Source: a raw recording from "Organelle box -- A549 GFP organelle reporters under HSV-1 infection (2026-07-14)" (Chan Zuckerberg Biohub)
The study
Live A549 human lung adenocarcinoma cells, each well carrying one GFP-tagged organelle marker, are left uninfected or given mCherry-tagged herpes simplex virus 1 (HSV-1) at MOI 3 and imaged every 3 h on a spinning-disk confocal.

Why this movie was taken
It is one of 32 infected fields (wells C3, D3) with this marker; 18 uninfected fields (A3, B3) are controls. The collection pairs organelle, virus, DNA and label-free images over time; nobody chose this field for what it shows. Top left: GFP, labelled ATG101 (autophagosome formation sites), but the name is doubtful: the pattern matches EDC4 (P-bodies) on other plates, so lines may have been swapped. Top right: label-free phase, one plane. Bottom left: viral mCherry, which fills infected cells, one plane. Bottom right: Hoechst (DNA), one plane. Seven frames, 0 to 18 h after virus was added; 0.351 µm per pixel. GFP is a maximum projection that may not span the cells' depth. Fluorescence has fixed contrast, gamma 0.7, and can saturate; bleaching, drift and focus are uncorrected. Cells can move, divide or detach unseen between frames.

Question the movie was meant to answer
Do the GFP pattern, cell shape, nuclear DNA stain and viral mCherry signal change after virus is added, and if so when and in which cells?

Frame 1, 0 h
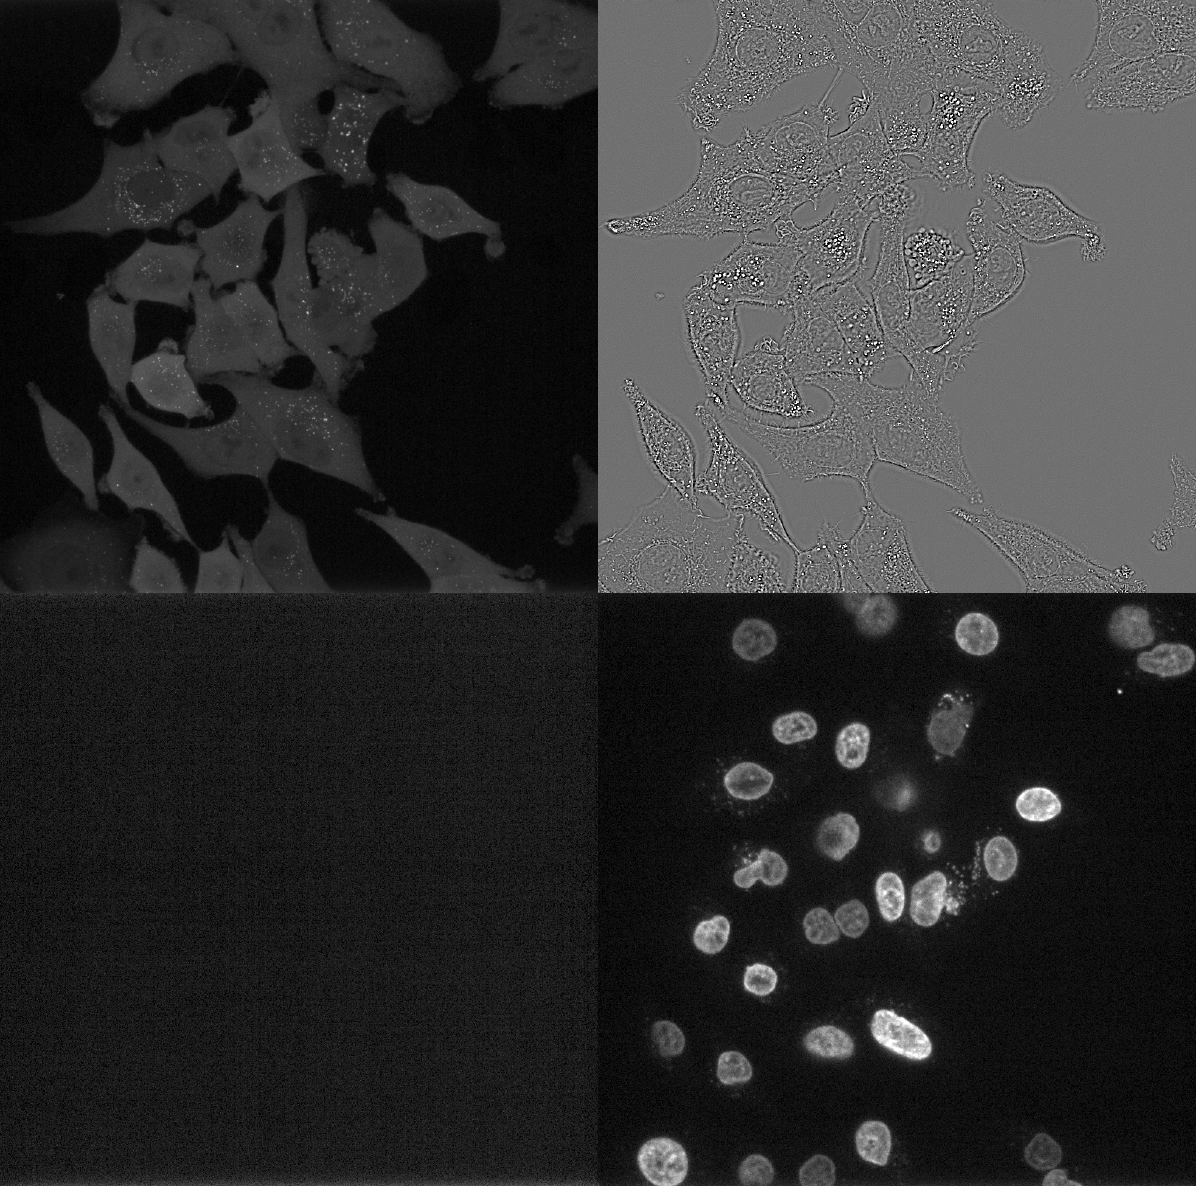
These A549 lung epithelial cells are at the start of an HSV-1 challenge and still look uninfected. HSV-1 is known to deliver its DNA to the nucleus, take over host transcription and build replication compartments there. The virus also shuts down host protein synthesis, partly by degrading mRNA with a protein carried in the virion (PMC11083458), and can inhibit autophagy in a way that depends on cell type (PMC9655901). Viral mCherry is at background in every cell, as expected before viral genes have been expressed; it cannot show which cells have already taken up virus.

Most cells are spread and adherent in a loose island, with thin edges and pointed processes. Their oval nuclei have textured chromatin and darker gaps, probably nucleoli. The GFP-tagged protein is mostly diffuse through the cell, with a minority in small puncta that are numerous in a few cells and sparse in others. If the tag is on ATG101, the puncta would be sites where autophagosomes begin; if on EDC4, they would be P-bodies, where mRNA is stored and decapped. The pattern alone does not decide.

Some cells already look stressed. A rounded, granular cell in the central cluster has a small nucleus, a second rounded body above the cluster carries a Hoechst blur outside the focal plane, and several cells have Hoechst specks outside the nucleus, perhaps debris or dye in lysosomes. Later damage must be judged against this baseline.

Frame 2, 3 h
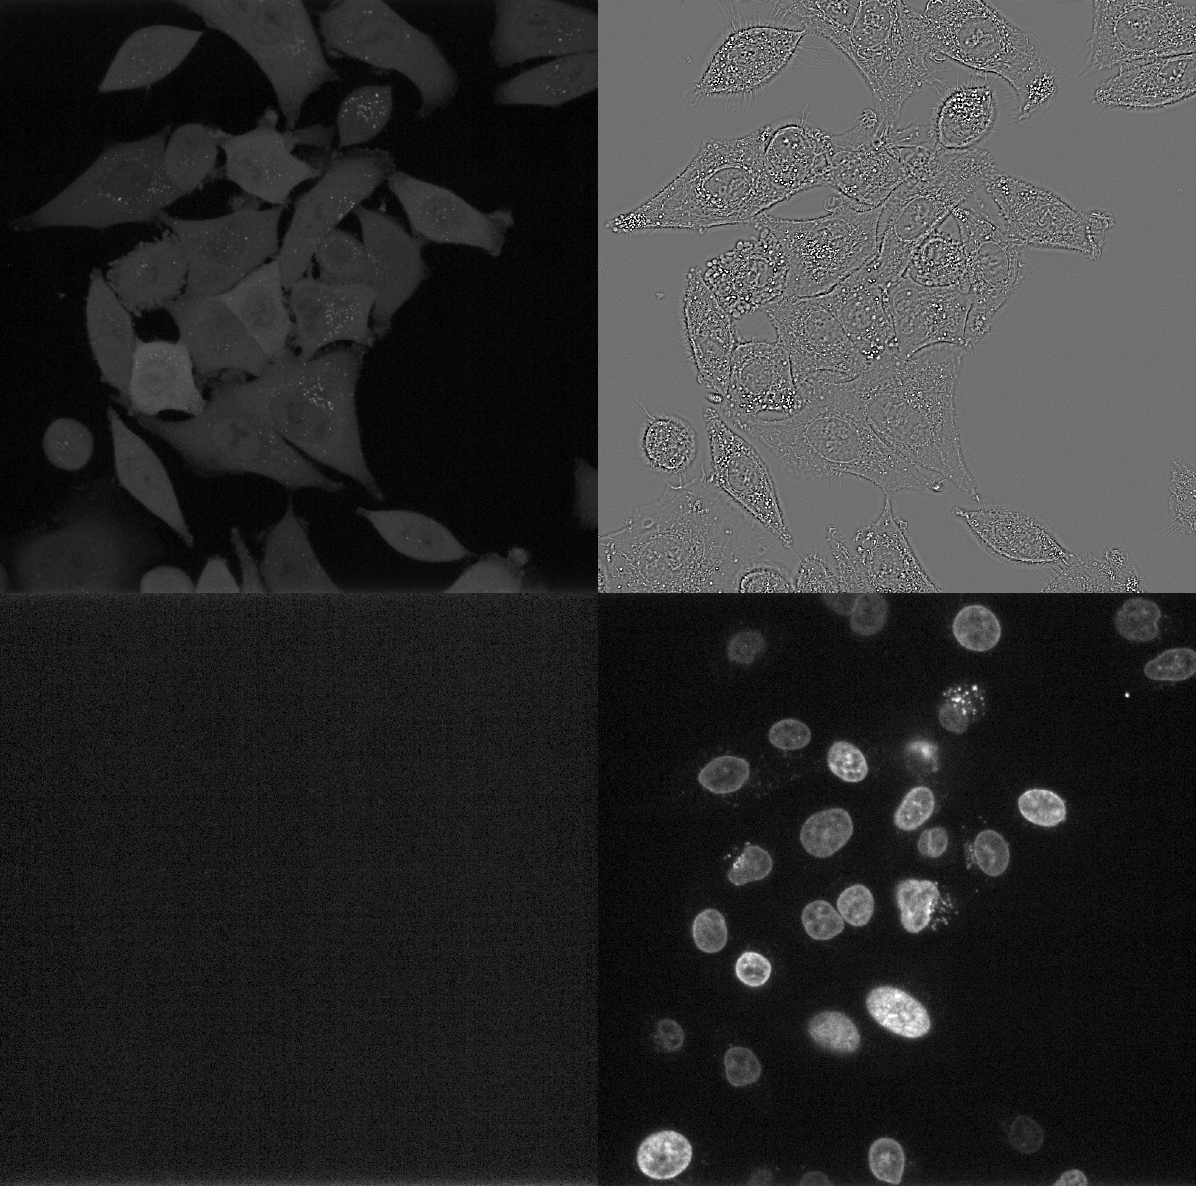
Several cells have pulled in their edges before any viral mCherry can be detected. A broad cell at the top of the island is now a spindle ringed by fine retraction fibres, the puncta-rich cell in the upper island has become compact, and a spindle cell at the lower left has rounded up. That rounded cell keeps a dim interphase-type nucleus rather than condensed chromosomes, which argues against mitosis. Early viral gene expression, known to begin within a few hours and to disturb adhesion, could explain this. Uninfected fields of the same line gain covered area over these 3 h while this field loses some, so handling stress or ordinary motility is a weaker explanation, though still possible for single cells. Most neighbours remain spread.

GFP puncta are sparser in several cells, including those around the left-hand nucleus, but persist in the compact cell and a large lower cell. Two of three uninfected fields lose about half of their puncta per cell area in the same interval, so this early loss needs no virus; a response to handling or a change of focus could produce it. The large lower nucleus keeps its size, and no clear replication compartments are evident.

Above the cluster, a dense Hoechst blur persists outside the focal plane, probably an abnormal cell that predates any viral effect.

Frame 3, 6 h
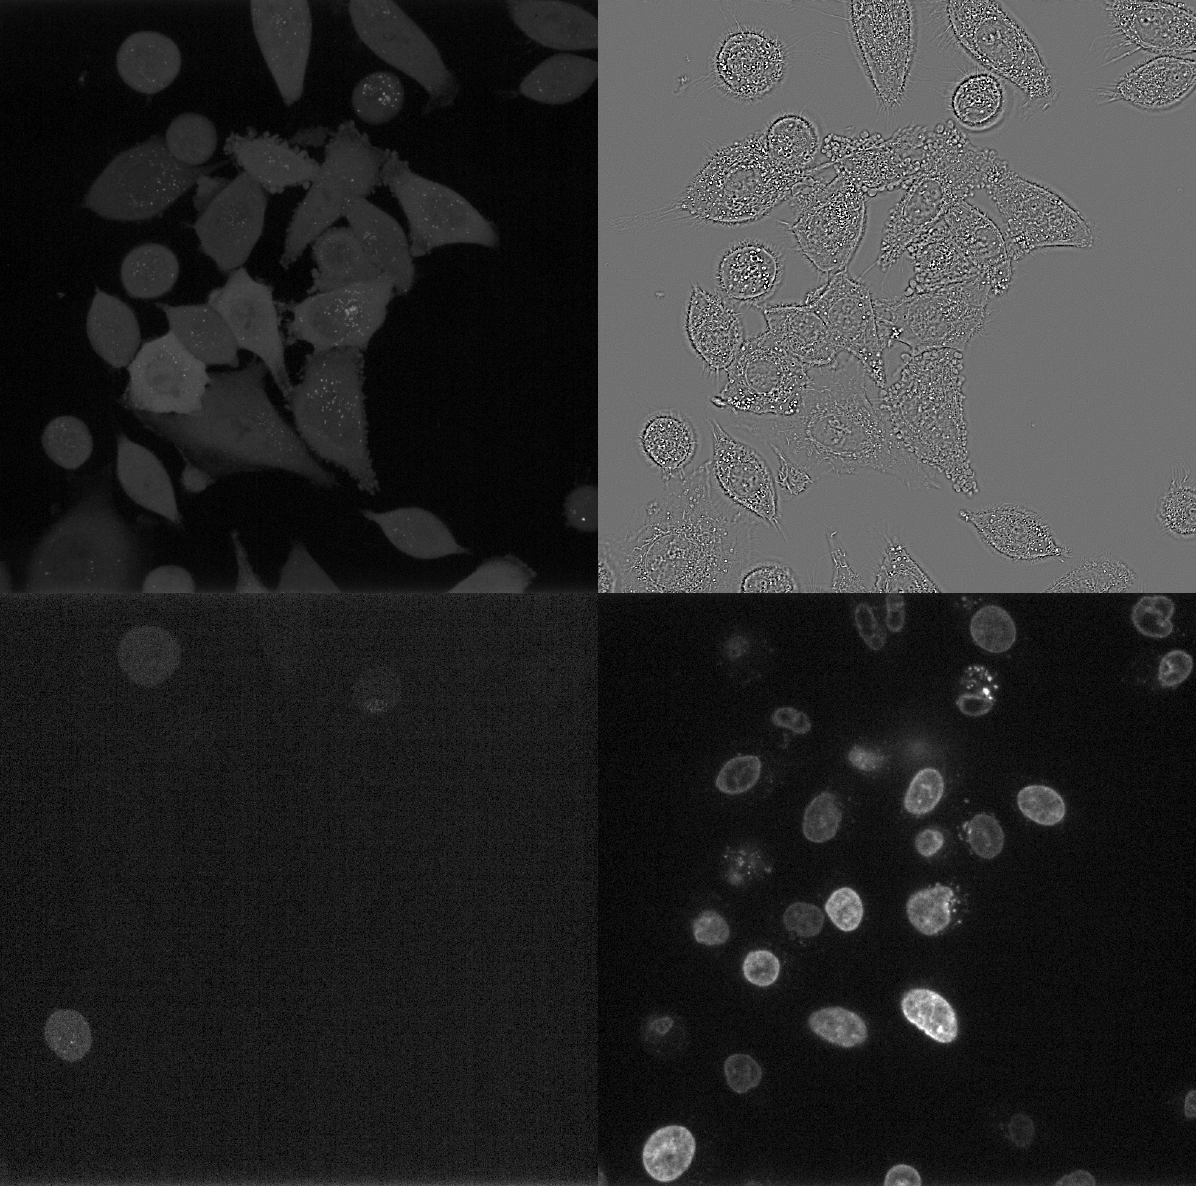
Viral gene expression has now clearly reached detectable levels in three cells: the spindle at the top (now a sphere), the compact puncta-rich cell and the rounded lower-left cell, where mCherry is clearest. A tapering cell at the upper edge is just emerging from background. The three clear positives were all retracting or rounded at 3 h, so early infection now better explains those changes, though height may make rounded cells easier to detect. Another left-hand cell has rounded without clear mCherry.

Several nuclei, including those at the upper edge and in the puncta-rich cell, now show Hoechst confined to a rim or a few strands around a dark interior. Growing viral replication compartments, known to push host chromatin outward as they merge and expand (PMC6832731), probably cause this; uninfected nuclei keep their even texture. Some of these cells lack obvious mCherry, so reporter-negative does not mean uninfected.

Many island cells have drawn apart or developed knobbly edges, suggesting weakened adhesion and cortical disturbance, while uninfected cells keep spreading. GFP puncta persist in the puncta-rich cell and in two reporter-negative cells, central and lower, and brighten in the central one, so the 3 h loss does not generalise.

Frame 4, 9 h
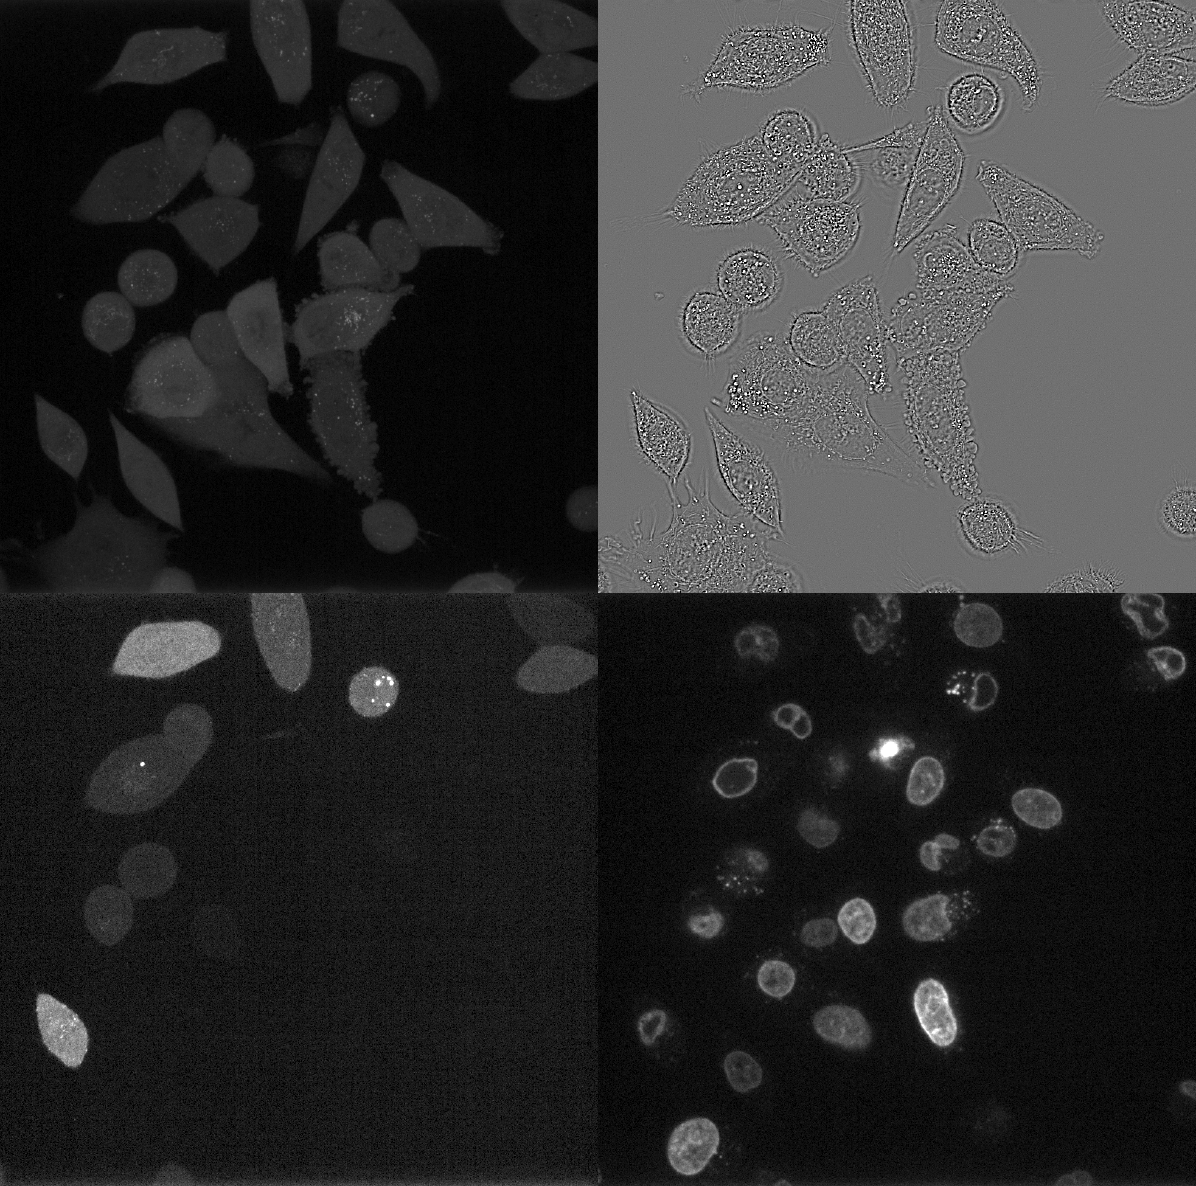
Viral gene expression is now spreading through many cells. mCherry has risen several-fold or more in the three cells clearly positive at 6 h, and is now evident in cells at the upper edge, the large upper-left cell with its rounded neighbour, and rounded left-hand cells. Several of these nuclei already had marginated Hoechst at 6 h without clear mCherry, so chromatin reorganisation can precede detectable reporter. The upper-left nucleus is now almost an empty ring, consistent with replication compartments filling it, and its first bright mCherry focus lies inside that ring. The central and lower island remains mostly reporter-negative, with only two cells barely above background, suggesting later or slower infection.

Rounding is not a one-way path to death: the top sphere and rounded lower-left cell have elongated again while brightening, so adhesion partly recovered. A reporter-negative lower cell instead narrows and stays blebbed. Near the upper island, a dense, bright Hoechst mass is now sharp inside a small, round, GFP-dim body beside a thin tapering cell. It is probably a dying cell; a Hoechst blur lay near here from the start, so it may have come into focus rather than condensed now.

GFP puncta have faded in the upper-left cell but persist in the blebbing and central cells, neither of which shows mCherry. One faded cell is too few to link dispersal to infection, and focus may contribute.

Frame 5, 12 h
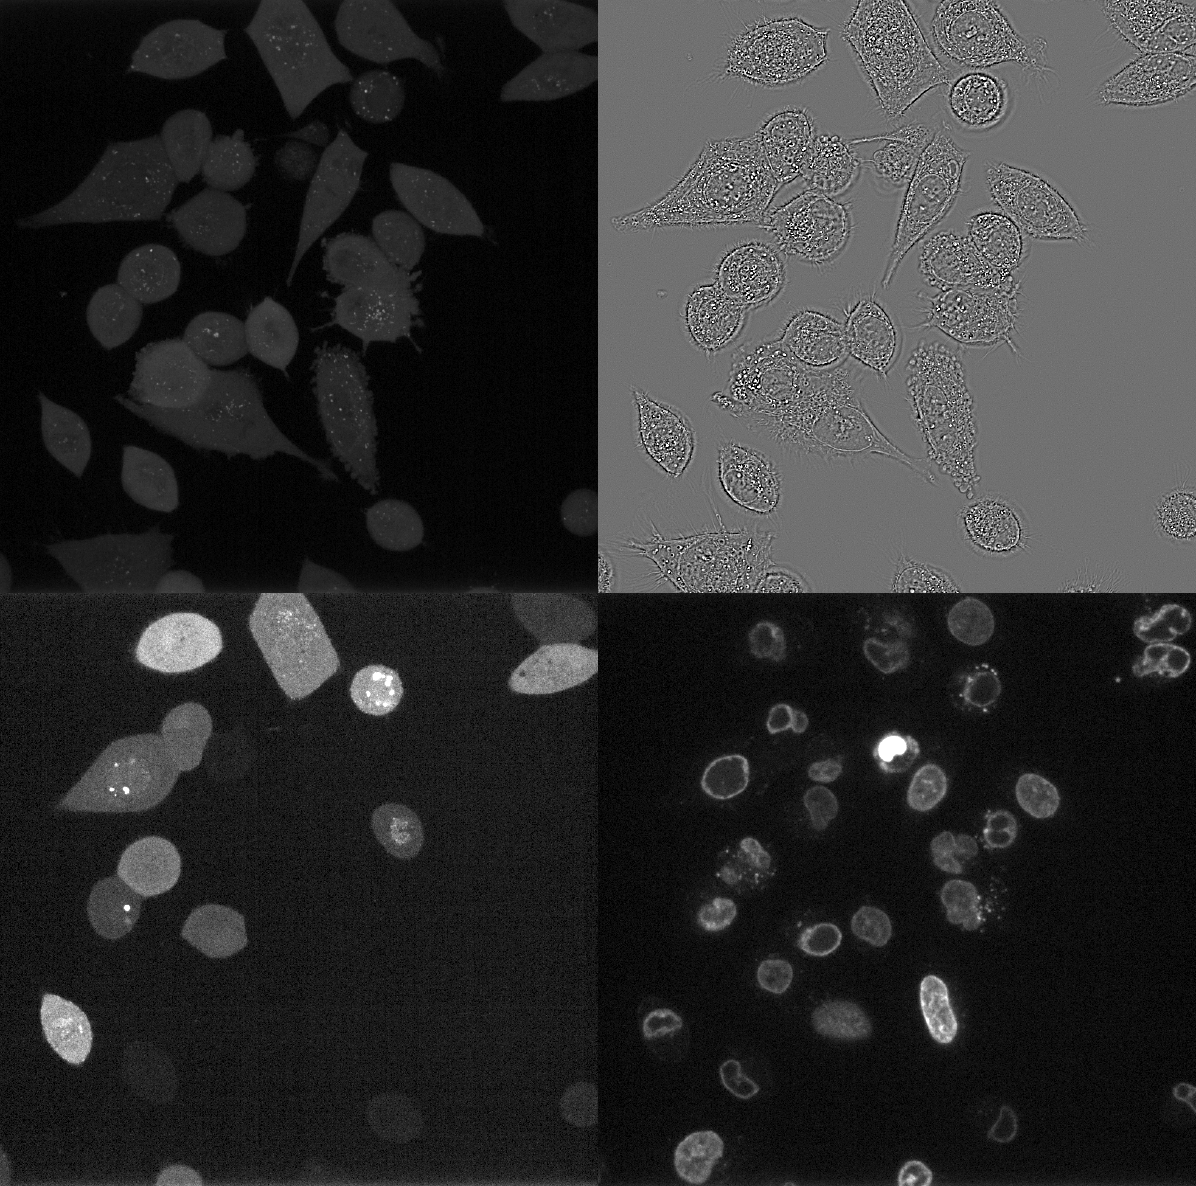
Infection is advancing in already positive cells and recruiting others out of step. mCherry rises clearly in the rounded cell beside the right-hand island and in the central rounded cell, both barely above background at 9 h. The central cell's nucleus changed from evenly stained to a Hoechst rim, as did the lower-left spindle's, whose mCherry is still only faint; expanding replication compartments are the likely cause. Faint signal also appears in the isolated rounded cell below the island.

Viral protein is also concentrating inside nuclei. Bright mCherry foci enlarge in the puncta-rich cell and multiply within the Hoechst ring of the upper-left nucleus, and the right-hand cell has granular signal inside its nucleus. These could be assembly sites or aggregates; tagged capsid protein is known to form nuclear aggregates (PMC3432071), but which viral protein carries this tag is not stated.

Shape still does not track reporter level: a strongly positive upper-edge cell spreads, while reporter-negative island cells contract into spiky forms. The dense, probably dying nucleus persists in its small, round, GFP-dim body.

GFP puncta are again evident in the upper-left cell, so its 9 h fading was not lasting loss; focus may have contributed. They persist in the blebbing cell.

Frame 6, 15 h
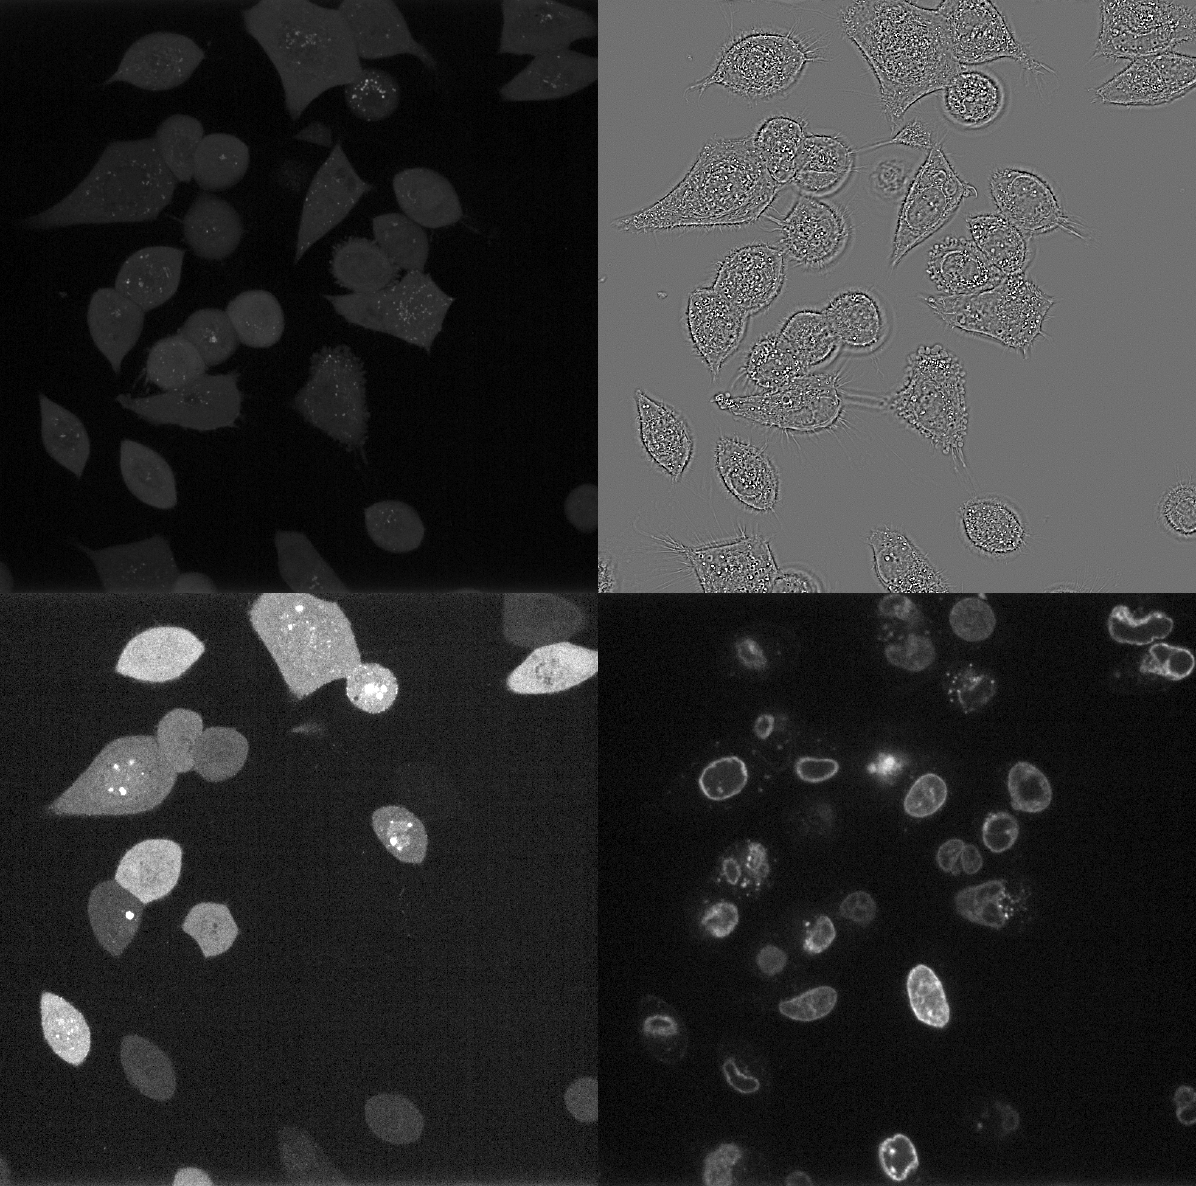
Infection is still reaching new cells while earlier ones mature. A spiky, barely positive cell beside the large upper-left cell has become a smooth sphere with clear mCherry, and its textured nucleus is now a Hoechst rim, probably as replication compartments displace chromatin. The reporter also rises in the lower-left spindle and the isolated rounded cells below the island. A right-island cell shows rim-like Hoechst with barely detectable mCherry, again suggesting that nuclear change can come first.

Viral protein grains in the right-hand nucleus have consolidated into a few large foci, and the upper-edge cell now has them too, favouring progressive accumulation over a brief fluctuation.

The dense nucleus near the upper island looks dimmer and granular, but its round body has lost phase detail and GFP in the same frame. It has probably slipped out of the focal plane, so no step in its death can be read here. Reporter-negative cells diverge: one central cell rounds, its broad neighbour retracts, but the puncta-rich right-island cell flattens its spiky edge. GFP puncta persist there and are more conspicuous in the compact infected cell, so infection does not uniformly disperse them.

